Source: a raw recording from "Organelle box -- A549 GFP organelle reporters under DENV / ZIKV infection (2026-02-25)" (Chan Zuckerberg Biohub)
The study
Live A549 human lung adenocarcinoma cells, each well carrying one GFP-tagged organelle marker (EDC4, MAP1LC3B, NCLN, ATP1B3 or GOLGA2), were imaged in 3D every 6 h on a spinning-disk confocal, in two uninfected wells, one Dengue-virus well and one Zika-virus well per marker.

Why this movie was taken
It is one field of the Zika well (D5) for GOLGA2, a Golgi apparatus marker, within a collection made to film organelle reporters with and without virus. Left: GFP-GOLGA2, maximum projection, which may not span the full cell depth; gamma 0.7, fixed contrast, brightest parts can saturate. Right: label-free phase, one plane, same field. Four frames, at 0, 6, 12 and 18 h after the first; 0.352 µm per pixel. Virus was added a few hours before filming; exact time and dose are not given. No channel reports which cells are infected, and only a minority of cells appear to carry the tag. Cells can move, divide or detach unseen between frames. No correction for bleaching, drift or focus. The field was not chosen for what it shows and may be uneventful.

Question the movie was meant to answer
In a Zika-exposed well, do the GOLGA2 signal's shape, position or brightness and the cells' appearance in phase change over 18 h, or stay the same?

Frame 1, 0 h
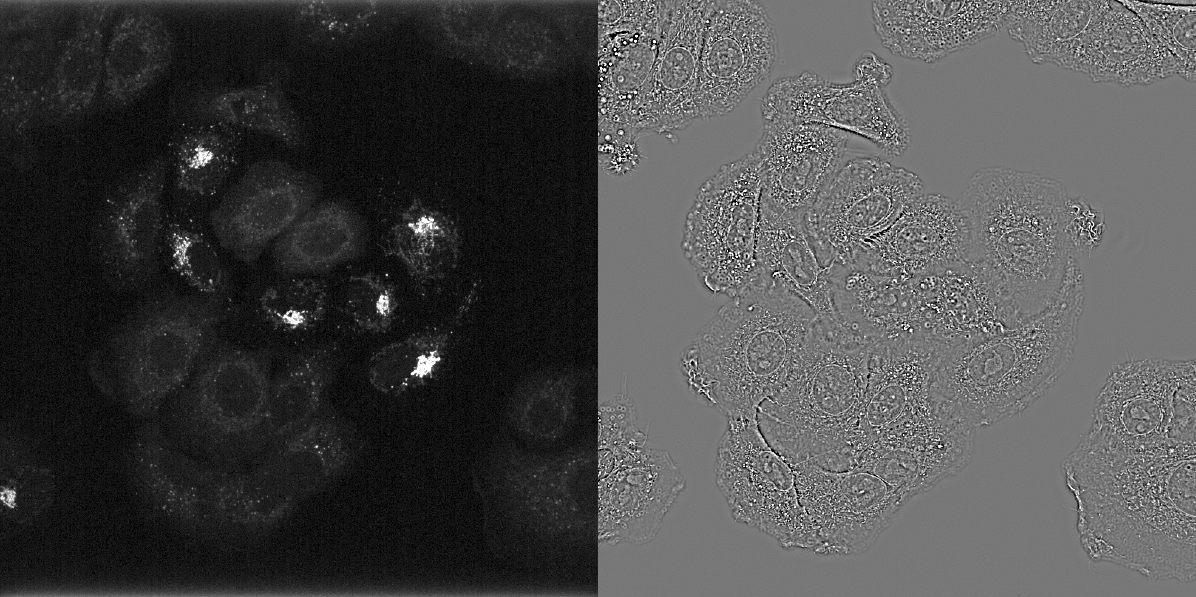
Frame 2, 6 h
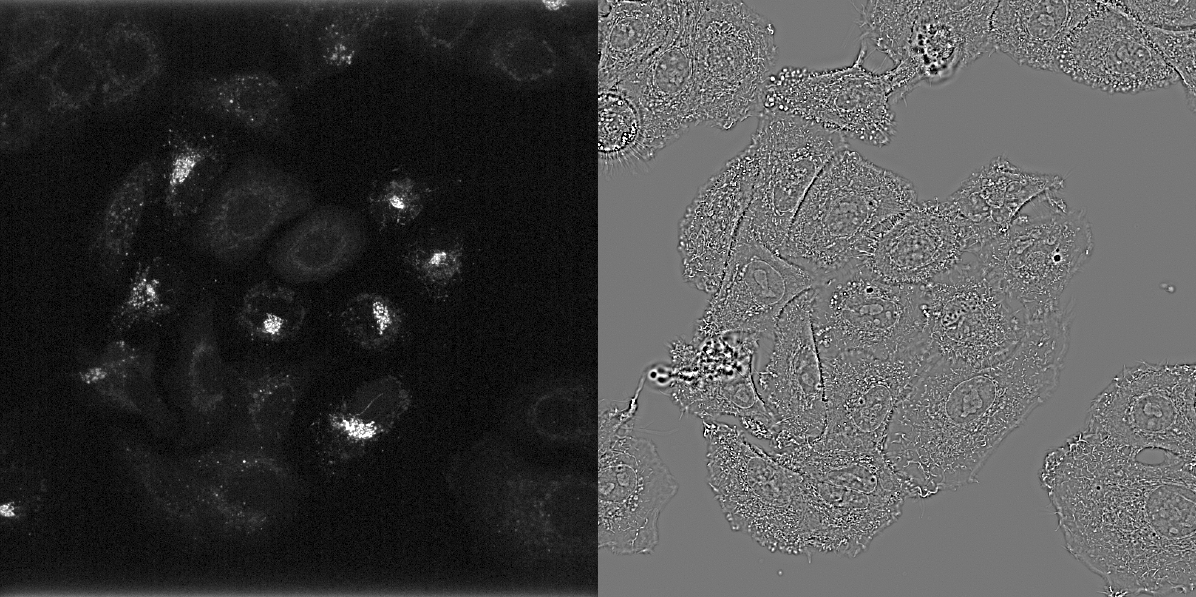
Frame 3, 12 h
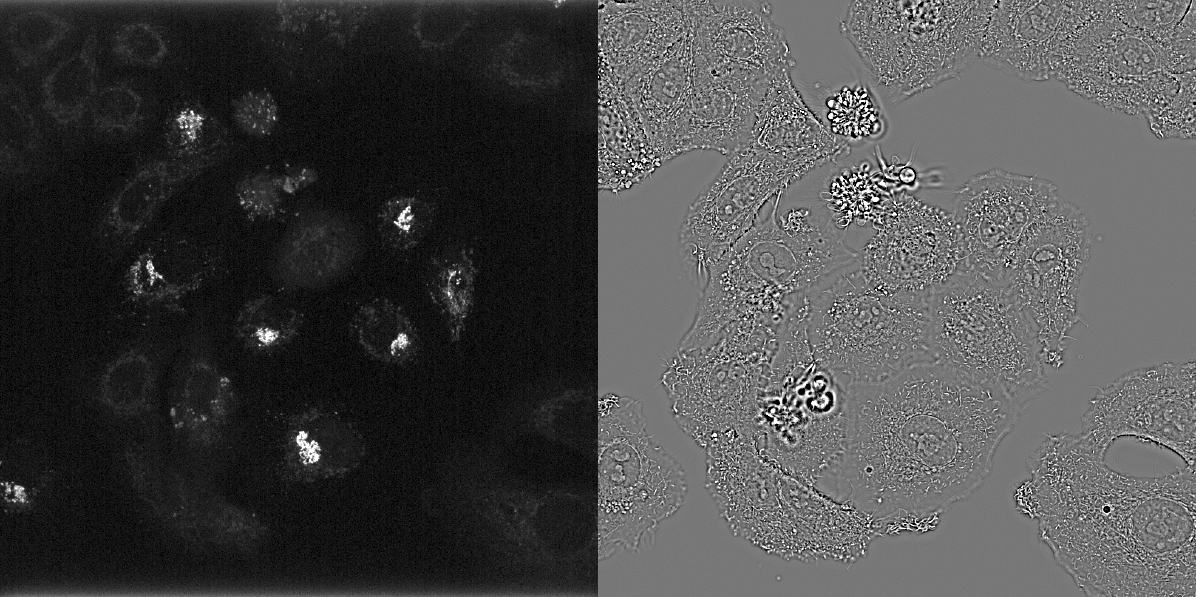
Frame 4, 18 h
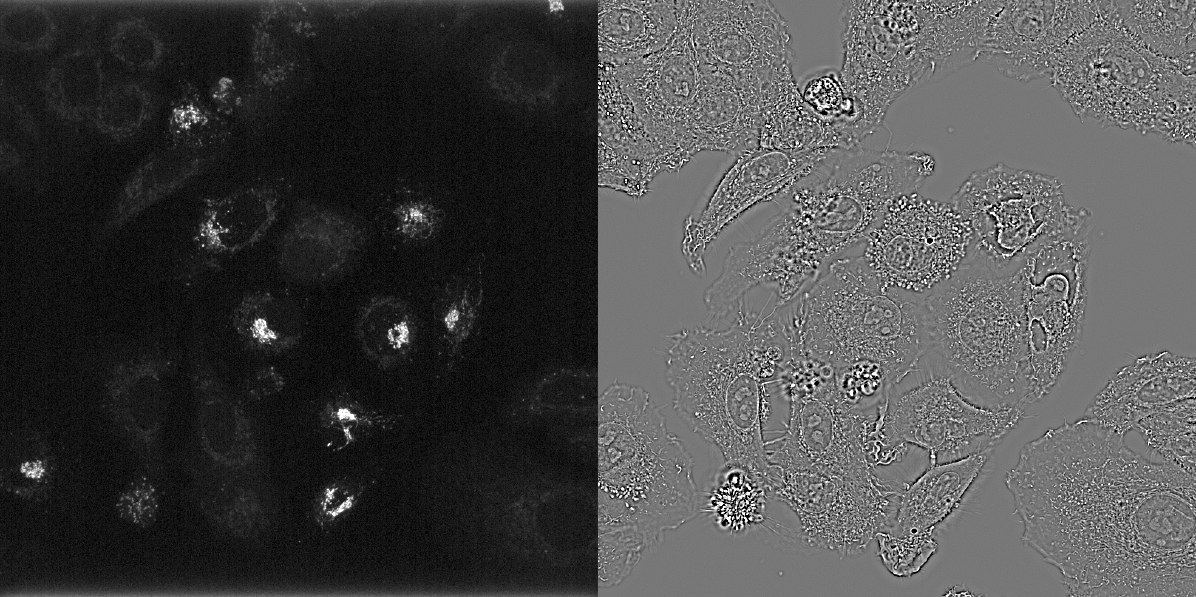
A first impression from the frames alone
Presumed sisters partly exchange Golgi compactness. Frames: at 12 h one has a tight ribbon-like Golgi and the other, elongated, has loosened strands. At 18 h the elongated cell's signal is compact while the sister's has become a radiating granular cluster. Inference: ribbon compactness in a living cell can reverse within 6 h, perhaps following cell tension or microtubule organisation. A single time point showing a loose Golgi would therefore be a weak sign of viral damage.

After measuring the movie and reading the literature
One Golgi loosens, then tightens, within hours
In one cell of a Zika-exposed dish the Golgi stretched out and was compact again six hours later, while its probable sister's Golgi became grainier; large Golgi changes also occur in uninfected cells, but none tracked there matched this full reversal, and the cause is unknown.

The Golgi ribbon is gathered near the cell centre by microtubules and is repeatedly rearranged. Do opposite changes in two probable sisters mean more than that? Infection, 3D shape, microtubules and intermediate times could not be tested, so every cause here is inference.

In one cell the reversal is real. The lower cell's bright Golgi had a radius of gyration of 1.88, 4.65 and 1.86 um at 6, 12 and 18 h, with light nearly conserved and noise SDs up to 0.06 um. The sister changed less clearly: its light spread over a larger area (17.1 to 28.5 um2) and it lost bright pixels, but its core did not widen at the 30 or 40 % level. It became dim and granular. The exchange is thus one pair, one interval, with only one half robust.

The division is inferred from one Golgi becoming two of similar summed light. A swap would need crossings of 28-39 um against 4-11 um for staying. Saturation is excluded by capping. Projection is unlikely for the lower cell but not excluded, and could contribute to the upper cell's dimming.

Is it ordinary? Single 6 h changes above 2 um occurred in 4 of 23 uninfected links, so a large change of Golgi spread is not peculiar to the virus wells. But the full loosen-recompact sequence was rare in controls: 1 of 7 uninfected tracks by radius, none by both measures. That one cell formed a crescent and its half-light area did not rise. The lower cell's reversal was the largest of 30 tracks. Ordinary plasticity remains the best explanation, at about even odds.

The reader's caution about a single loose frame is therefore partly supported. Its driver, tension or shape, is untested: faint GFP haze was most elongated at 12 h in both cells (2.26 lower, 1.52 upper), when one Golgi was loosest and the other tightest. The phase panel shows a rimmed inclusion beside the lower Golgi at 12 h and heavy contours in both cells at 18 h. Vacuoles, folds, gaps or debris cannot be told apart in one plane, so a cytopathic contribution stays open.

No paper accompanies the record, and none was found. The nearest opened work, PMC7290758, shows reversible compact and extended Golgi through the RPE1 cell cycle. PMC8648732 shows GM130 dispersal under Zika and dengue in other cells. What is left is one A549 cell, in a Zika-exposed well, whose Golgi recompacted without a second division being seen: a modest case of a known kind, useful as a caution.

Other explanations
1) Displacement or disruption by inclusions, bays or vacuoles, possibly infection-related (about 25 %). FOR: a rimmed oval by the lower Golgi at 12 h; heavy contours in both cells at 18 h, ringing the area of the upper granular Golgi. AGAINST: one phase plane; nature unknown; lower Golgi compact when its contours are strongest; infection not reported.
2) Shape or tension change (about 10 %): haze aspect agrees in 1 of 2 cells, disagrees in 1 of 2.
3) Projection, rotation or focus (about 10 %): lower-cell light is nearly conserved (187 -> 169) and the neighbour stays sharp, but z-stacks are unavailable, so it is not excluded. Partial clipping could explain the upper cell's 17 % light loss.
4) Identity swap (about 3 %): needs 28-39 um crossings; no dense tracking.
5) Cell cycle: G1 compaction and S-phase spreading are published, but recompaction without a new division is not that programme; no cell-cycle marker.
6) Saturation/gamma: capping at 0.6 keeps both changes (lower 37.7 -> 21.1, upper 21.2 -> 30.8 um2); rejected.

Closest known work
PMC7290758 (nearest; opened at passages): live 3D imaging of uninfected RPE1 cells; Golgi compact in G1, extended in S/G2 with high variance, compact again around mitosis; microtubule-dependent. Same: reversible ribbon compactness in healthy living cells. Differs: tied to cell cycle, other cell line, no virus. Left as new: one A549 cell in a Zika-exposed well going compact-loose-compact over 12 h with no second division seen.
PMC8648732 (opened at passages): GM130 expansion/dispersal in dengue- or Zika-infected BHK-21, Vero E6 and mosquito cells. Same marker and viruses; not A549; the passages read show no live reversal. Means a loose Golgi can be viral.
PMC13225716 (opened at passages): A549 Golgi predominantly organised, stays intact on loss of adhesion. Same cell line; does not support an adhesion driver.
PMC6127727 (not opened, abstract): fibroblast Golgi disorganises on loss of adhesion and is restored on re-adhesion.
PMC8834581, PMC6616279 (not opened): reviews.

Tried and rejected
Phase correlation for drift was unusable (phase-image correlation about 0.002). Fixed-threshold Rg showed the upper cell shrinking (2.66 -> 2.13 um at threshold 0.3) because it dimmed; relative measures used instead. The first automated comparison capped links at 21 um and included mergers, so its maximum displacement is not used against a swap. The stricter comparison still rejected many links (48 of 115), left only 7 uninfected three-frame tracks (1 from uninfected1_6), and may retain binucleate cells or divisions; no infected-versus-uninfected rate is claimed. My first claim that elongation refutes the shape idea was withdrawn after measuring haze aspect ratio. Hand-picked control cells were chosen for apparent change.

